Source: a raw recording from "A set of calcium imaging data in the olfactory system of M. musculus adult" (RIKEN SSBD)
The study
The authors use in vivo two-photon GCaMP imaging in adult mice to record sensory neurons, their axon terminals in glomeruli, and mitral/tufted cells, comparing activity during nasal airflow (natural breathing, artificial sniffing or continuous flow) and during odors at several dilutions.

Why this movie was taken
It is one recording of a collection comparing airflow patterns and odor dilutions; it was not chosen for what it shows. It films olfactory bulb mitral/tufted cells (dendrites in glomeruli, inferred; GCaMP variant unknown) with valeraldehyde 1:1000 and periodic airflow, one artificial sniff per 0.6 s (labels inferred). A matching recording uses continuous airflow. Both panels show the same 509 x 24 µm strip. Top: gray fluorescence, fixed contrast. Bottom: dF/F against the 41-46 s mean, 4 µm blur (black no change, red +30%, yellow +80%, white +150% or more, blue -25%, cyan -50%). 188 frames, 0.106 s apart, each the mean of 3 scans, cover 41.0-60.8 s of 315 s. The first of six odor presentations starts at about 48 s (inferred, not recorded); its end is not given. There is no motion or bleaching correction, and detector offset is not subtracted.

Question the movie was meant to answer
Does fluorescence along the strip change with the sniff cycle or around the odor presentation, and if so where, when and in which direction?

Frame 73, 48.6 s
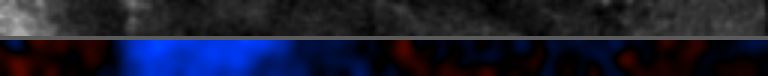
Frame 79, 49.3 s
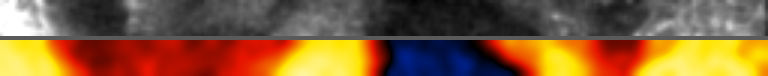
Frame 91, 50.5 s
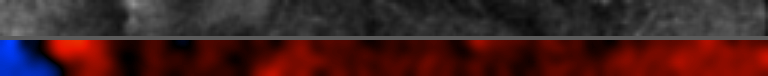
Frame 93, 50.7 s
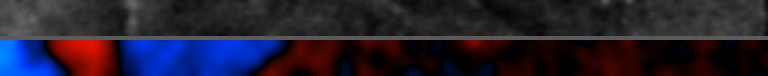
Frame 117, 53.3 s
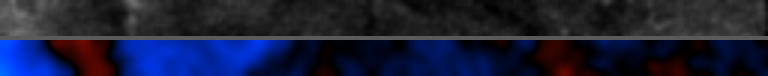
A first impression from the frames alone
Post-odor depression follows airflow drive, not the size of the odor response. Seen: the 100 µm neuropil rose only about 25-40% during odor, then fell to about 42% below its mean at 51.6 s and missed about two beats. The far zones exceeded 150% and settled near their means without a comparable undershoot. Intrinsic fatigue or receptor adaptation caused by a glomerulus's own odor response would predict the opposite ranking. Inference: the depression could be removal of tonic airflow-linked drive, inhibition recruited by the strongly excited neighbours, or odor acting as an inverse agonist or antagonist on these receptors. Airflow failure is unlikely, because neighbouring tufts kept cycling. Because only glomeruli with ongoing activity have much fluorescence to lose, a floor effect could hide equal inhibition elsewhere.

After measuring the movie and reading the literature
Two odor-excited patches go quiet after odor
After a short odor, two of seven patches of mouse olfactory bulb, the two that pulse most with nasal airflow, go quiet for about a second, but they also dip when the airflow is steady and both had been excited by the odor, so airflow and odor cannot be separated as the cause.

The cause of this depression was not tested, and only one odor presentation per airflow regime was available. What can be checked is whether it is real and whether it follows airflow rather than odor.

Some mitral and tufted dendrites brighten with every artificial sniff. After a brief valeraldehyde pulse, the two most strongly sniff-driven of seven zones went dark. Over about two sniffs the 100 µm neuropil fell 28% and the end patch 24%, against at most 5% in pre-odor windows. The neuropil skipped two beats while neighbouring zones kept cycling. In-plane drift was small. The observation is confirmed. Six of the seven zones were excited by the odor: two of these dipped deeply, one by 2-4%, three not at all.

The continuous-airflow recording of the same strip is the most useful control. The same two zones dip, by 15% and 13%. The neuropil shows no detectable sniff cycle there, with the same fit that finds a clear one in the periodic movie. Its odor peak is equal in both recordings (about 68 units) and its floor similar (6.1 and 4.9), although its baseline is 37 with pulsed and 15 with steady airflow. Its modest odor percentage in the pulsed movie is therefore largely a baseline effect: with steady flow it rises 71% on average. It is a real odor responder, which speaks against inverse agonism. The pulsed floor is also well below normal troughs, so lost beats alone are not enough.

Other measurements favour the first reader. Undershoot ranks with airflow modulation (-0.86, seven zones), and in the continuous movie slightly better with airflow modulation (-0.89) than with odor size (-0.79). The end patch dips further with pulsed airflow, so a common floor holds in only one of two zones. Odor peaks of three other excited zones differ between regimes, so the odor drive was not identical. The far zone, excited most, barely dips. But the airflow ranking rests on two zones, and two other modulated zones do not dip. Steady airflow could supply tonic drive as well, so the two readings remain entangled.

I infer after-suppression limited to particular odor-excited glomeruli, by receptor-neuron adaptation or local feedback, seen where ongoing activity can be lost (about 0.45), with loss of airflow drive as the main rival (about 0.3). Lateral inhibition appears in the mid zone, but with the opposite timing.

The nearest paper opened links mitral/tufted suppression to reduced excitatory drive (PMC8059884). What is left is the pulsed-against-steady comparison in two zones, which the unread source paper may already plot.

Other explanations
1. Removal or adaptation of airflow-linked drive (first reader's leading reading), probability about 0.3. FOR: the two deepest dips are in the two most sniff-modulated zones (amplitude 20.9% and 14.8%, next 5.5%); rank correlation of undershoot with modulation -0.86 over 7 zones (p = 0.014), and continuous-movie undershoot ranks with periodic modulation at -0.89 (p = 0.007), slightly better than with odor size (-0.79, p = 0.036); periodic undershoot does not rank significantly with odor size (-0.43, p = 0.34); the end patch dips deeper with pulsed airflow. AGAINST: it rests on 2 of 7 zones; the neighbouring and mid zones are modulated by about 5% and do not dip; with the neuropil-side columns (x 125-270) removed but the end patch kept, the column correlation falls to -0.28 (p = 0.09, columns not independent); the neuropil dips with no detectable sniff cycle. Steady flow may still give tonic drive, so this is not excluded.
2. Lateral inhibition from excited neighbours, about 0.15. FOR: mid zone suppressed during odor. AGAINST: it recovers when the neuropil is depressed, and the neuropil rises while neighbours are excited. A slow selective pathway is not excluded.
3. Inverse agonism or antagonism, about 0.05. AGAINST: both depressed zones are excited by the odor in both movies.
4. Airflow failure, drift or bleaching, about 0.03. AGAINST: other zones keep cycling, little shift, signal recovers. Focus change untested.
5. Floor effect hiding equal inhibition elsewhere: compatible with any of the above; cannot be excluded without detector offset. At its minimum the neuropil is the darkest tissue in the strip.

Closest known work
NEAREST, opened: PMC8059884. Mitral/tufted suppression usually comes with reduced glutamate drive, attributed to OSN adaptation, receptor inhibition or less ongoing external tufted drive; suppression was very rare in glomeruli with excitatory glutamate signals. Same: suppression as loss of ongoing drive. Left as new: two zones excited first and depressed afterwards, compared between pulsed and steady airflow.
PMC13116878 (opened): basal glomerular activity is glomerulus-specific and partly airflow-driven, allowing graded decreases. Differs: no post-odor undershoot in passages read.
PMC3578271 (opened): odor-inhibited and OFF juxtaglomerular cells. Differs: cells, inhibition at onset.
PMC11908152 (opened in part): excitation and suppression grow together across glomeruli. Differs: across concentrations.
PMC3610170 (opened in part): sniff-linked habituating responses. Differs: no matching undershoot in passages read.
PMC7335155 (opened in part): mixture antagonism at receptors. Differs: mixtures.
PMC3027679 (opened in part): airflow recruits mitral/tufted rhythm. Differs: no post-odor analysis in passages read.
PMC4585128 (not opened, abstract opening): habituation after 30 s odor. Differs: much longer stimulus.

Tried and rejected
- Gray-panel dF/F gave -63% for the neuropil, inflated by the display black point; replaced by colour-map inversion.
- Column-bin correlations are not used as evidence for either side: columns within a zone are not independent.
- A shared floor as a general rule: rejected, holds in 1 of 2 depressed zones.
- After-suppression as a general rule for excited zones: rejected, 2 of 6 deep, 1 of 6 shallow, 3 of 6 none.
- Drift as the cause: unlikely. Continuous end-patch recovery fit (0.25 s) begins after most of the recovery; not used.
- Ten searches did not return the presumed source paper.

